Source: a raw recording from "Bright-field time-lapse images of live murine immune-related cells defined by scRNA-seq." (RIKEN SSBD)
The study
The depositors filmed single live mouse cells in bright field, then isolated each with an automated cell picker and profiled it by single-cell RNA sequencing, which gave its type. One set covers three cell lines (T cell, leukemia, hematopoietic progenitor); the other covers primary CD4+ T, CD8+ T and B cells from blood.

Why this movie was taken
It is one of many recordings in a collection pairing the label-free appearance of a cell with its sequencing-defined type, and was not chosen for any event. This cell was typed as the hematopoietic progenitor line; the three lines were imaged as a mixture (inferred from the file name). Greyscale transmitted light, Nikon Ti2-E inverted microscope, 20x objective, one focal plane; brightness is optical contrast and depends on focus, not a reporter. 30 frames, 1 min apart, 0 to 29 min. The field is a 32 x 32 µm crop, enlarged 4x from 100 x 100 px (0.08 µm per pixel as shown), with fixed contrast and no averaging. The crop appears re-centred on the cell in each frame (inferred), so travel across the dish cannot be read. No treatment, stimulus or control is recorded; medium, temperature and substrate are unknown.

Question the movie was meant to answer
What do the outline, surface and internal texture of this cell look like in bright field, and do they change, and how, over 29 min?

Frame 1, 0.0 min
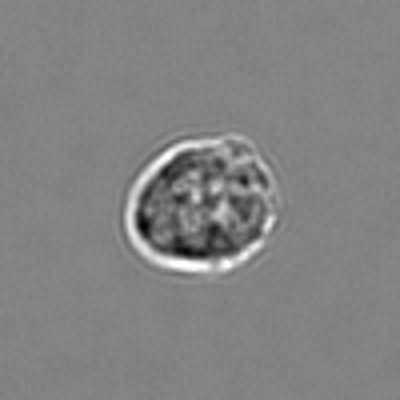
This is a single living mouse hematopoietic progenitor-line cell, a blood precursor that normally grows in suspension or loosely attached. Such cells typically have a large nucleus in modest cytoplasm packed with mitochondria, vesicles and granules. Beneath the plasma membrane lies an actomyosin cortex, whose tension rounds the cell up. Where actin polymerises against the membrane, or the membrane detaches from the cortex, the cell pushes out ruffles, lamellipodia or blebs, so its outline reports the balance between contraction and protrusion. With no stimulus recorded, the movie probes this baseline behaviour over 29 minutes, in a cell later typed by its RNA.

At the start the cell is compact, about 12 by 11 µm, and appears intact, but its surface is not uniform. Around one broad side the edge is smooth and strongly refracting, as expected of a thick, rounded margin under tension. On the opposite side the rim becomes thin and uneven, and a low bulge rises at one shoulder, probably a thinner protrusion or ruffle, though a shallow bleb or local focus difference could look similar. The interior is coarsely mottled, consistent with crowded organelles, and no nuclear boundary can be traced with confidence. One frame cannot show whether this asymmetry is a lasting front–rear polarity or a passing fluctuation.

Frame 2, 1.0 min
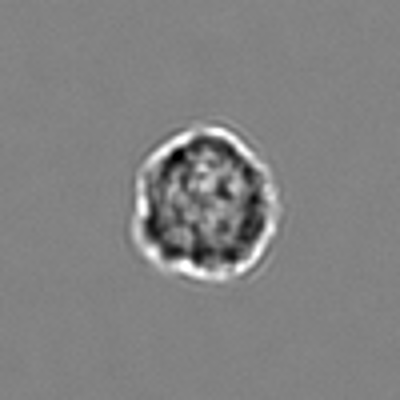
The cell has remodelled its surface within a minute, so the lopsided outline at the start did not persist as a fixed front and rear. The low shoulder bulge is gone, and a firmer, refracting margin now runs where it stood. The formerly smooth broad side has become angular, with shallow lobes separated by small notches, while the middle of the formerly thin side is still dim and beaded, with a faint outer fringe. Weak patches are therefore scattered round most of the outline instead of gathered on one side. Cortical actin typically turns over within a few tens of seconds in other animal cells [PMC6080608], so this interval is long enough for one protrusion to be withdrawn and others to start. Probably myosin-driven contraction took back the bulge while weaker patches of cortex elsewhere gave way or were pushed outward.

The cell's overall size is little changed, at roughly 12 µm across, which suggests its contents were redistributed without marked swelling or shrinkage. The mottled interior has also rearranged too much to match individual granules. A loosely attached cell could instead have rolled, showing us a different face, and one-minute sampling cannot exclude that.

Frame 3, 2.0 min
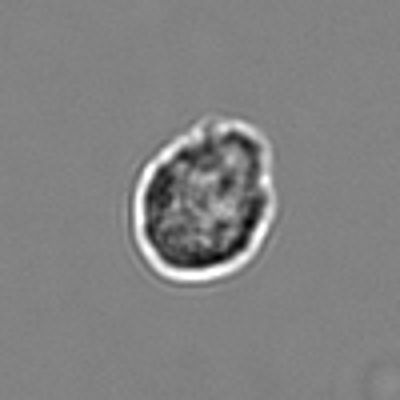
The cell has become lopsided again, now elongated to about 14 by 11 µm, with one end pushed out as a broad lobe and the opposite end drawn into a smooth, rounded margin. The notches that broke up that opposite margin a minute ago are gone, as expected if the cortex there is now under more even tension. The lobe is set off from the cell body by an indentation on each side, and a small, faint bump sits at one of them, probably a thin ruffle or a young bleb.

Mottled material lies within the lobe, so cytoplasm has entered it and it is more than a thin membrane sheet. Probably contraction around the body drives cytoplasm toward a weaker patch of cortex, although local actin polymerisation could also push it out. Two dark spots in the interior keep nearly the same positions as before, which argues weakly against a large roll. Whether this end becomes a lasting front remains open.

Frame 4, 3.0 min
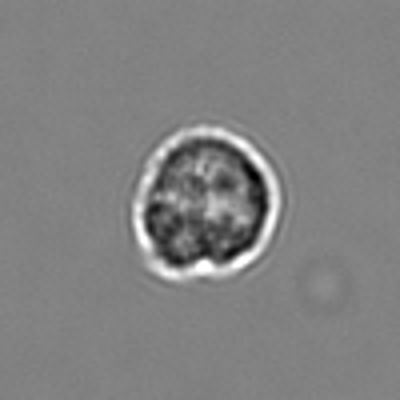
The cell has withdrawn its lobe and rounded up again, to about 12 µm in both directions, so the end that was pushed out a minute ago did not become a lasting front. Its two flanking indentations and the small faint bump are gone, leaving a smooth, continuous margin. Probably an actomyosin cortex re-formed or contracted under the lobe and drove its cytoplasm back into the body.

The opposite pole, smooth at 2 min, has now buckled inward at a sharp notch between two shallow bulges. This could be a locally contracted patch of cortex, or simply a crease between two weaker patches bulging outward. The notch lies on one side only, so it is no evidence of a division furrow.

One dark interior spot stays close to its earlier position while much of the surrounding mottling changes, again arguing weakly against a large roll. Deformation is shifting around the surface rather than building on one side.

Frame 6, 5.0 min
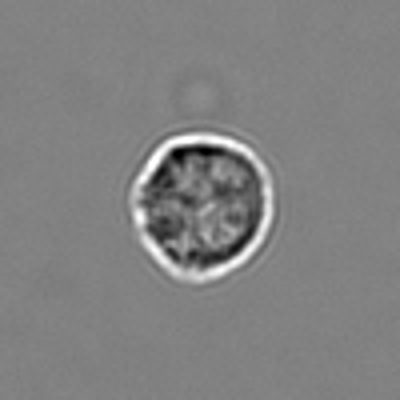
The cell releases the inward notch and keeps reshaping its edge, so the crease did not deepen, further evidence against a division furrow. By 4 min the cortex is scalloped into several shallow facets, with a faint, thin-rimmed bump close to where the notch had been. By 5 min that bump is gone and this side is smooth and rounded, while one flank has become angular, its rim thin and uneven at the corner. Probably a small bleb or ruffle was retracted as cortical actin re-formed beneath it, while tension became uneven elsewhere.

The cell stays about 11–12 µm across, so there is no clear swelling or shrinkage. The interior mottling cannot be matched reliably, weakening the earlier argument against rolling. A faint out-of-focus particle also shifts by almost 20 µm relative to the cell over two minutes; the cell may be moving, crawling or drifting, but the particle could equally be floating past.

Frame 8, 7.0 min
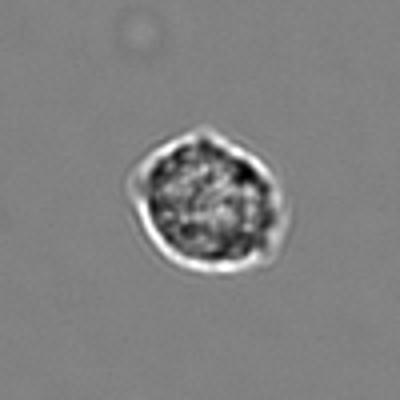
The cell now protrudes from several places at once, where earlier it mostly had one dominant lobe or notch. At 6 min it raises a broad, low dome with a dim, uneven rim at one pole while the rest of the margin is smooth. Mottled cytoplasm fills the dome, suggesting the cortex there had yielded. By 7 min the dome has narrowed to a small peak, and two pale, thin-edged protrusions stand out on opposite flanks, a small one and a wider crescent reaching about 1 to 1.5 µm.

Both look clear of granules, as expected of thin actin-rich ruffles or young blebs before organelles enter; bright field cannot separate these. The angular flank seen at 5 min had smoothed by 6 min, so the small protrusion near it is probably new.

The cell remains about 12 to 13 µm across, and no side holds a lasting front. The distant particle's position relative to the cell changes by about 8 µm, then barely 1.5 µm, so their relative motion is not steady.

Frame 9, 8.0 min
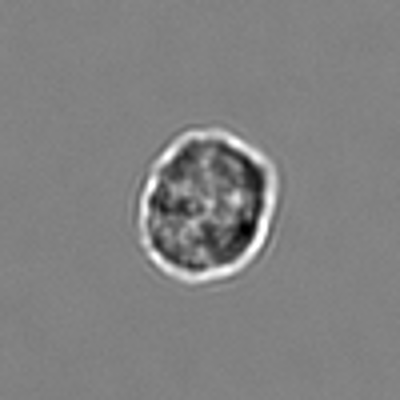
The cell has taken back all three of the protrusions it carried a minute ago, and a firm, continuous margin now encloses it. The small flank protrusion, the wider crescent opposite and the narrow peak are all gone, leaving an oval of about 12 by 11 µm. Their loss within one frame interval fits short-lived ruffles or small blebs, with contractile cortex probably restored beneath the membrane. Tension is still not perfectly even: one pole is flattened, one shoulder is angular, and a shallow dent marks the opposite flank.

The projected outline is narrower across the former protrusions and slightly longer at right angles, so this looks like reshaping rather than clear volume loss. Inside, the mottling is coarser and darker material lines one flank. Organelles may have shifted, but a roll or small focus change could do the same, and a roll could also hide a protrusion above or below the focal plane.

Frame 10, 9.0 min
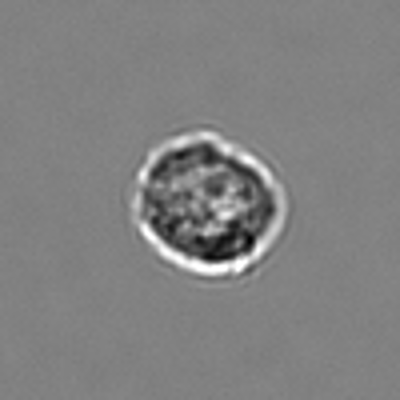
The cell has swapped its long and short axes in a minute, widening from about 11 to 12.5 µm across the flanks while shortening slightly between the poles. Both flanks now carry a dimmer, softer rim where they extend, one as a broad, low bulge, whereas the pole between them keeps a thick, strongly refracting margin. Probably the cortex yielded or actin pushed outward at the flanks while tension elsewhere held. Mottled cytoplasm lies beneath the larger bulge, so it is more than a thin ruffle. A shallow notch indents one shoulder, and a small irregularity breaks the otherwise smooth polar rim, so tension remains uneven.

The darker material that lined one flank now gathers mainly at the adjacent pole. With the change of axis, this would fit a partial turn of the whole cell, but the mottling does not rotate as a recognisable pattern; organelle redistribution or a focus change remains possible. The cell shows no clear swelling and still no lasting front.

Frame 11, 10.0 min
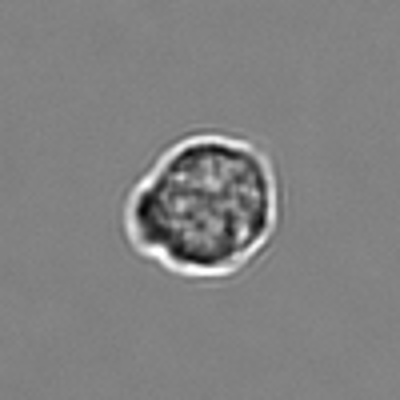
The cell has shifted its protrusion to the other flank: the larger bulge has retracted into a flatter, angular edge, while the flank that bore the smaller swelling now pushes out a broad lobe. The lobe is about 6 µm wide at its base, stands roughly 1.5 µm out, and is set off by an indentation on each side, much like the one at 2 min. Dark material fills it, so cytoplasm has probably entered it. Cortical contraction elsewhere could have driven that flow into a weaker patch, though actin pushing from within remains possible.

The shoulder notch has largely smoothed out, and the cell still measures about 12 by 11 µm, which fits redistribution better than swelling. The rest of the interior is a rounded, mottled region with a dark border. This might reflect a large nucleus, with cytoplasm displaced into the lobe, but no nuclear envelope can be identified. The dark polar material has also thinned, so a partial roll or focus change could contribute.

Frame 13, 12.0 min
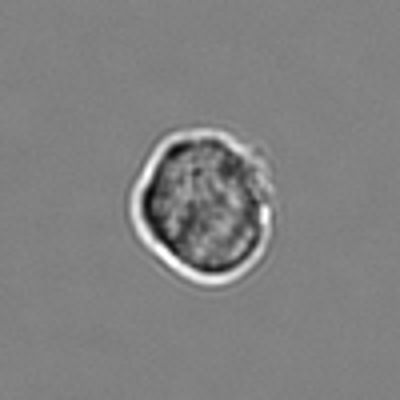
The cell retracts its flank lobe in stages, then roughens its surface on the opposite side. At 11 min the lobe has shrunk to a knob about 3 to 4 µm wide, holding two dark spots and cut off from the body by a sharp notch. The rim beside it is broken and uneven, while a smooth dome rises at the neighbouring pole. By 12 min the knob and notch are gone and that flank is smooth and firm, probably because contractile cortex re-formed beneath the membrane and drove the cytoplasm back.

The opposite shoulder now carries a ragged, pale fringe about 5 µm long where the refracting rim is interrupted. Its crinkled edge suggests a folded, actin-rich ruffle more than a single smooth bleb, although a cluster of tiny blebs could look similar. A roll could also have carried the uneven patch from 11 min to this side. The interior looks finer and lower in contrast, which may partly reflect focus. The cell remains about 11 by 12 µm, without clear swelling.

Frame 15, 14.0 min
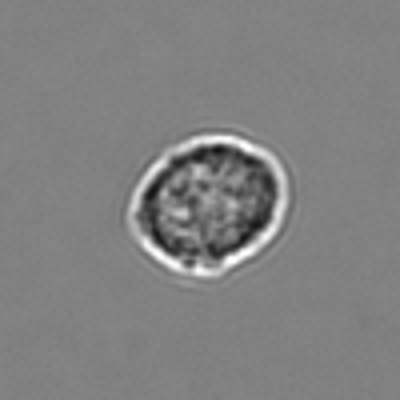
The cell again smooths one rough patch while its surface becomes irregular elsewhere, ending as a firmer, more evenly bounded oval. By 13 min the ragged fringe has gone and a long, almost straight margin runs along that shoulder, but a smaller uneven patch, about 3 µm long, interrupts the rim at the other shoulder. By 14 min that too is smooth, and what remains is a low corner on the opposite side, with a dark spot against its rim, plus a slightly softened end. Probably ruffles or small blebs fold back within a minute as cortical actin and myosin restore tension, while another weak patch forms.

Alternatively, a single uneven region is shrinking as the cell turns: dark material lies near each irregularity in succession. The mottling cannot be matched well enough to decide, so a roll stays a serious possibility. The long axis has also swung, to about 13 by 11 µm, without clear swelling.

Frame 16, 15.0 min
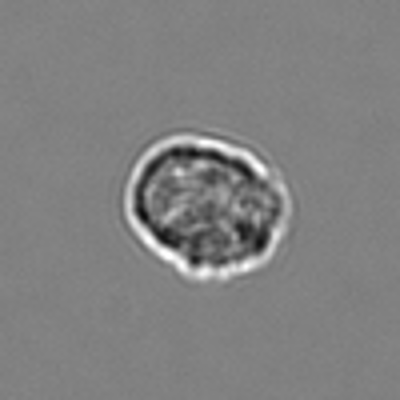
The cell now divides its surface into a smooth half under apparently even tension and an opposite half that is yielding in two places. The end that was softened a minute ago has firmed into a continuous, strongly refracting arc. Across from it, a flank that was firm now bulges in a low dome about 5 µm wide, with a thin, dim and partly broken rim. Mottled cytoplasm reaches close to that rim, suggesting that the cortex there weakened and let cytoplasm in, although actin-driven pushing is also possible.

The low corner has not folded back like many earlier irregularities. It has broadened into a crinkled, beaded edge, probably a small ruffle or cluster of tiny blebs. A dark spot remains near the same place at its rim, which argues weakly against a large roll over this minute, although the interior mottling still cannot be matched.

The long axis has swung again, at about 13 by 11.5 µm, without clear swelling. Both weak sites lie on one half, but one frame does not establish a front.

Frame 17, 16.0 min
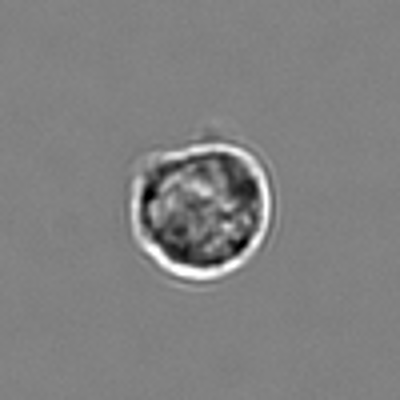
The cell pulls in both yielding sites and rounds up to about 11–12 µm across, so the weak half seen a minute ago was not an established front. The low dome and the crinkled, beaded edge are gone, replaced by a continuous, strongly refracting arc. Probably cortical actin re-formed under the membrane and myosin contraction returned the cytoplasm to the body.

The formerly smooth half has now given way at one shoulder, where the rim is interrupted over about 2 µm by a dim, pale fringe, with a dark spot just inside it. This could be a new ruffle or small bleb. A faint wisp just beyond the nearby pole may be a thin, out-of-focus protrusion or merely debris.

The projected area is roughly 15% smaller, but a cell that contracts and becomes taller would also cover less area, so volume loss is not shown. The rearranged mottling leaves a large roll possible.

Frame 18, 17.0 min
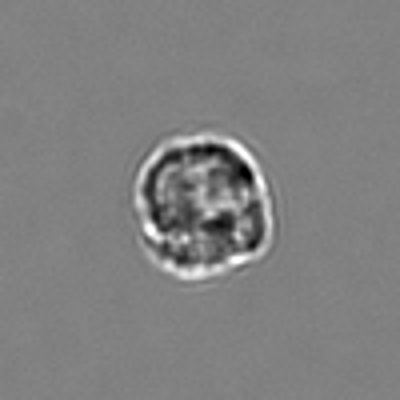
The cell closes the gap at its shoulder but loosens the margin it had just firmed, so the smooth arc at 16 min was only a brief state of even tension. The pale fringe is gone and a continuous rim runs there. The arc across from it is now beaded and uneven, with two new weak sites. At one, a short, strongly refracting rim segment turns inward while a thin, dim edge about 3 to 4 µm long lies outside it. This could be membrane lifting off the older cortex as a young bleb, or a ruffle overlapping the body. At the other, a blunt corner swells out with dark material inside, so cytoplasm has probably entered.

The faint wisp has disappeared, and its nature remains unknown. A dark spot near one flank stays close to its previous place, arguing weakly against a large roll, though an elongated dark patch appears deeper inside. At about 11 by 12 µm, the cell regains some projected area, as reversible reshaping would predict.

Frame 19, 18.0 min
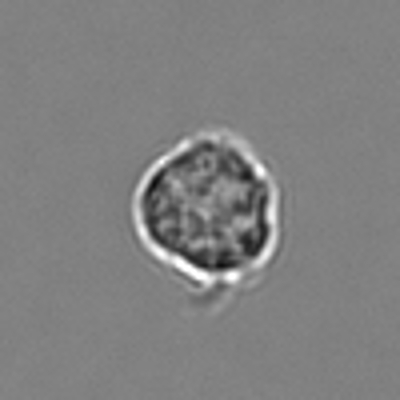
The cell closes one weak site and opens others, now sending a faint extension beyond its outline. The double edge seen a minute ago is gone: a nearly straight, strongly refracting margin replaces it, probably because the cortex re-formed and tightened there. At the end of that margin the rim is interrupted, and a dim, granule-free wisp reaches about 2 to 3 µm outward. Its apparent attachment at the gap suggests a thin ruffle or membrane fold lying partly out of focus, but debris against the cell could look similar, as with the wisp at 16 min.

The opposite pole, firm before, now peaks under a broad, pale rim, as if its cortex had yielded or actin were pushing outward. A small step and shallow dent mark the neighbouring flank. The blunt corner has rounded off.

The deep, elongated dark patch has disappeared and the mottling is finer, through organelle movement, a roll or focus. At about 11.5 by 12 µm, the cell shows no clear swelling.

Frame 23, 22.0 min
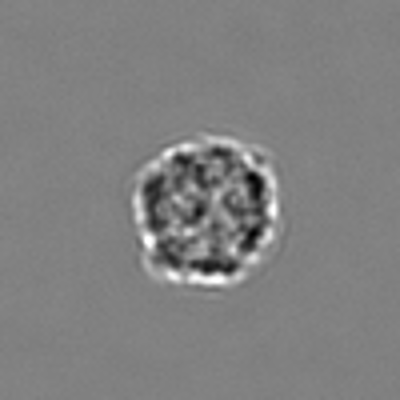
The cell first draws its surface completely taut, then loosens it almost all the way round. At 19 min most of the margin is already smooth, apart from one gap with a short, pale tab near where the wisp had been. The tab looks continuous with the rim, which favours a retracting ruffle or membrane fold over debris. By 20 min a continuous, strongly refracting rim encloses the cell, the most even outline so far, probably reflecting uniform cortical tension.

This lasts under two minutes. One pole frays at 21 min, and by 22 min the whole rim is beaded, with a low bulge at one shoulder and a small blister across from it. Probably many cortical patches ruffle or bleb together. The interior also turns coarser, with dark clumps beneath the rim, so a focus shift may exaggerate the change. The body stays about 12 µm across, reaching nearly 14 µm only between bulge and blister, and its projected area rises slightly. It therefore lacks the shrinkage that would support dying, although one frame cannot exclude early injury.

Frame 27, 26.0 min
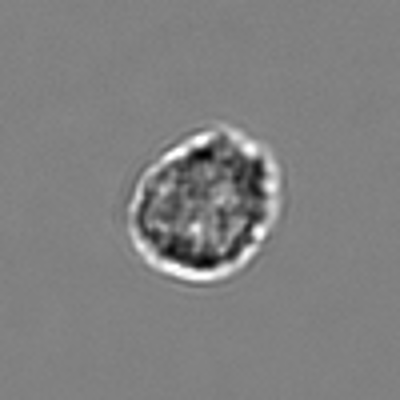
The cell recovers from its widespread fraying, pulls itself taut again, then yields on one side. By 23 min most of the rim is smooth, leaving one ragged, pale fringe about 5 µm long at a shoulder. By 24 min that fringe has been taken back, while the opposite shoulder is thinner-rimmed and angular, so a mild weakness has moved across the cell. By 25 min this too has firmed and the cell is nearly circular, about 11.5 µm across, as expected when cortical tension is almost uniform. This full recovery weakens the early-injury reading at 22 min.

By 26 min the cell stretches to roughly 13 by 11 µm. It raises a blunt peak with a dim rim, and the neighbouring flank becomes beaded, with a pale band outside brighter spots. Mottled material reaches into the peak, so cytoplasm has probably entered a weakened patch of cortex; the pale band could be a ruffle or membrane lifting off older cortex. The opposite margin stays firm. Dark material lines the inside of that firm margin as well as the beaded flank, so it does not single out the yielding side, and part of it is probably the optical partner of a steep edge.

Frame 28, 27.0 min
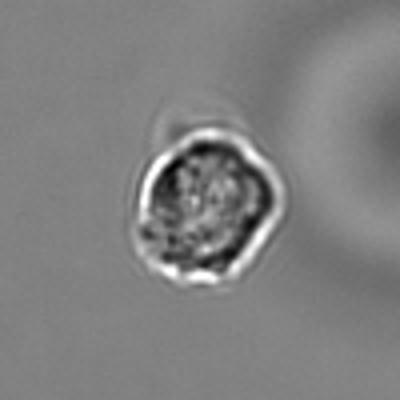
The cell has reversed its weak and firm sides within a minute, again without establishing a front. The peak and beaded flank are now bounded by a continuous, refracting rim, probably as cortical actin re-formed and myosin tightened it. The margin that had stayed firm has yielded: along about 3 µm its rim is dim and bulges slightly, with dark spots close to the edge, so cytoplasm has probably entered a weakened patch, and small notches break the neighbouring rim. A large roll could also have carried the weak side round.

Beyond the newly firm pole, a faint, granule-free veil about 7–8 µm wide reaches out roughly 2–3 µm. It may be a thin, out-of-focus lamellipodium or ruffle, broader than the wisp at 18 min. However, a large object far out of focus, probably a neighbouring cell floating above the focal plane, has arrived beside the cell in this same frame. Its blurred rings, over 15 µm across, come close to one flank, so stray diffraction or material carried with it could contribute to the veil.

A dark band lines mainly the firm rim; part of it is probably optical. At about 12 µm across, the cell shows no clear swelling.

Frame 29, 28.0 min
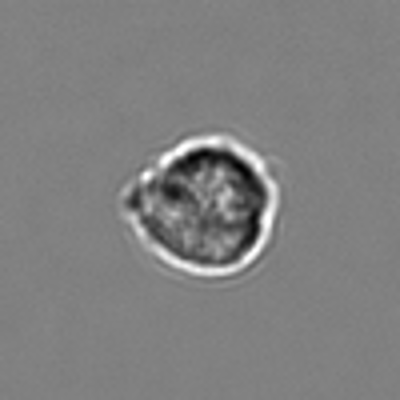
The cell tightens most of its surface and confines its yielding mainly to one small point. The margin that bulged and was notched a minute ago is now a smooth, refracting arc, probably because contractile cortex re-formed beneath it. Next to it, the cell pushes out a blunt peak about 3.5 µm wide and 1.5 µm high, with a dim tip and a broken, beaded rim on one side. A dark spot fills the tip, so some cytoplasm has probably entered this small bleb or ruffle.

The peak lies roughly 25° round the outline from the earlier bulge, which also held a dark spot near its edge. The same weak patch may have narrowed and been carried by a small turn, or a new one may have opened as the first closed; the rearranged mottling cannot decide.

The faint veil is gone, leaving only a tiny pale hook at one shoulder. A folded-back lamellipodium would fit, but the large out-of-focus object has left as well, so debris or an optical effect that came and went with it remains possible. At about 13 by 11.5 µm, the cell has mainly changed its long axis, without clear swelling.

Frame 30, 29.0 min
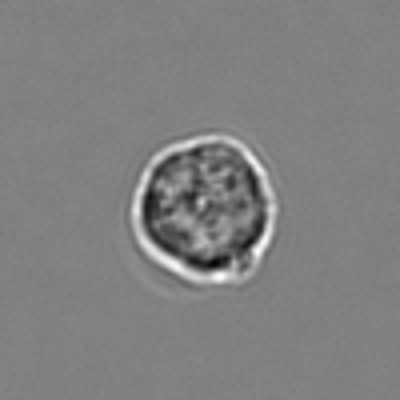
The cell pulls in its blunt peak and rounds up to about 11.5 by 12 µm, while one small patch of surface yields elsewhere. A continuous, refracting rim now covers the former peak, probably because cortical actin re-formed and myosin contraction returned its cytoplasm. Roughly 125° round the outline, a pocket about 2 µm wide sits in a gap in the firm rim, with a dim outer edge and a dark spot inside. A thin, pale line partly separates it from the body, as if membrane had lifted off older cortex into a young bleb, though a folded ruffle could look similar. A small turn cannot account for this shift, but a large roll could, and the finer mottling cannot be matched to exclude it.

A faint, granule-free crescent about 7–8 µm long has also appeared nearly 2 µm beyond an adjoining stretch of firm margin. With the large neighbour gone, this favours a thin sheet spread by the cell just out of focus, although loose material could look the same.

Over 29 minutes the cell has repeatedly loosened and re-tightened its surface within a minute or two, without a lasting front, division furrow or clear swelling. This suggests a living cell with an active cortex; bright field alone cannot separate actin-driven ruffling from pressure-driven blebbing.

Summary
This blood-precursor cell behaves as a small contractile body. An actomyosin cortex probably holds it round, while local actin growth or cortical weakening lets the surface push out. At 0 min one broad side was firm and the other thin and uneven; by 1 min weak patches were scattered round most of the outline. Cytoplasm-filled lobes or domes rose at 2, 6, 10, 15 and 26 min, each reshaped or withdrawn within about two minutes. Several thin protrusions appeared together at 7 min and were gone by 8 min. Yielding often moved to a different part of the outline, as at 15–16, 23–24 and 26–27 min, and where the cell bulged at one minute did not predict where it bulged at the next. The margin became almost uniformly taut at 20 min, frayed nearly all round at 22 min, and was taut again by 25 min. At 29 min one small pocket interrupted a firm rim, with a faint crescent beyond the margin nearby. The cell stayed about 11–14 µm across, with no lasting front, division furrow or clear swelling.

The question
The movie answers the question partly. It clearly shows that the cell's outline and surface change: a compact, rounded body alternates between a smooth, refracting margin (14, 20 and 25 min) and lobes, peaks, fringes or beading (0, 7, 18, 22 and 29 min), usually within one or two minutes. That pace suits blebs in other cells, which expand for about 10–30 s and retract over 1–2 min [PMC4632591], but does not exclude ruffles. The interior stays mottled, consistent with crowded organelles. Its pattern is partly retained at 1–3 min but later mostly changes between frames, and it does not rotate as a recognisable whole, so turning within the image plane is not supported; rolling out of it, organelle movement and focus shifts cannot be separated. Rim brightness is only a rough guide to tension, because the rim was on average brightest on one fixed side of the field, and other cells showed such biases in other directions. No nuclear boundary is certain, and one plane cannot give volume. Of two other cells typed as this line, one stayed smooth and nearly round while the other was often frayed and lobed, so this restlessness is neither unique nor universal.

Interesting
1. The cell swung from taut (20 min) to frayed (22 min) and back (25 min). This could reflect cell-wide changes in cortical tension, perhaps through Rho–myosin signalling. I am moderately sure of the surface change, and another cell of this line frayed similarly, but unsure of its cause, since focus may exaggerate it. Fast z-stacks with actin and myosin reporters, with and without a ROCK inhibitor, would test this.

2. Dark spots sat inside some weak sites (11, 14–16, 28 and 29 min), but they do not mark weak cortex in general: over the whole movie very dark material lay beneath about half of the firm rim and only about a quarter of the dim rim. The dark band under firm rim is probably largely optical; the spots in pockets may be organelles carried in with cytoplasm. Membrane and organelle dyes imaged in three dimensions every few seconds would separate these.

3. Faint, granule-free extensions appeared at 16, 18, 27 and 29 min. They may be thin sheets of membrane spread beyond the focal plane. My confidence is low: debris could look similar, and at 27 min a large out-of-focus object, probably another cell, lay close by. The crescent at 29 min appeared without that object. A membrane dye with an actin reporter, plus Arp2/3 inhibition, would test this.

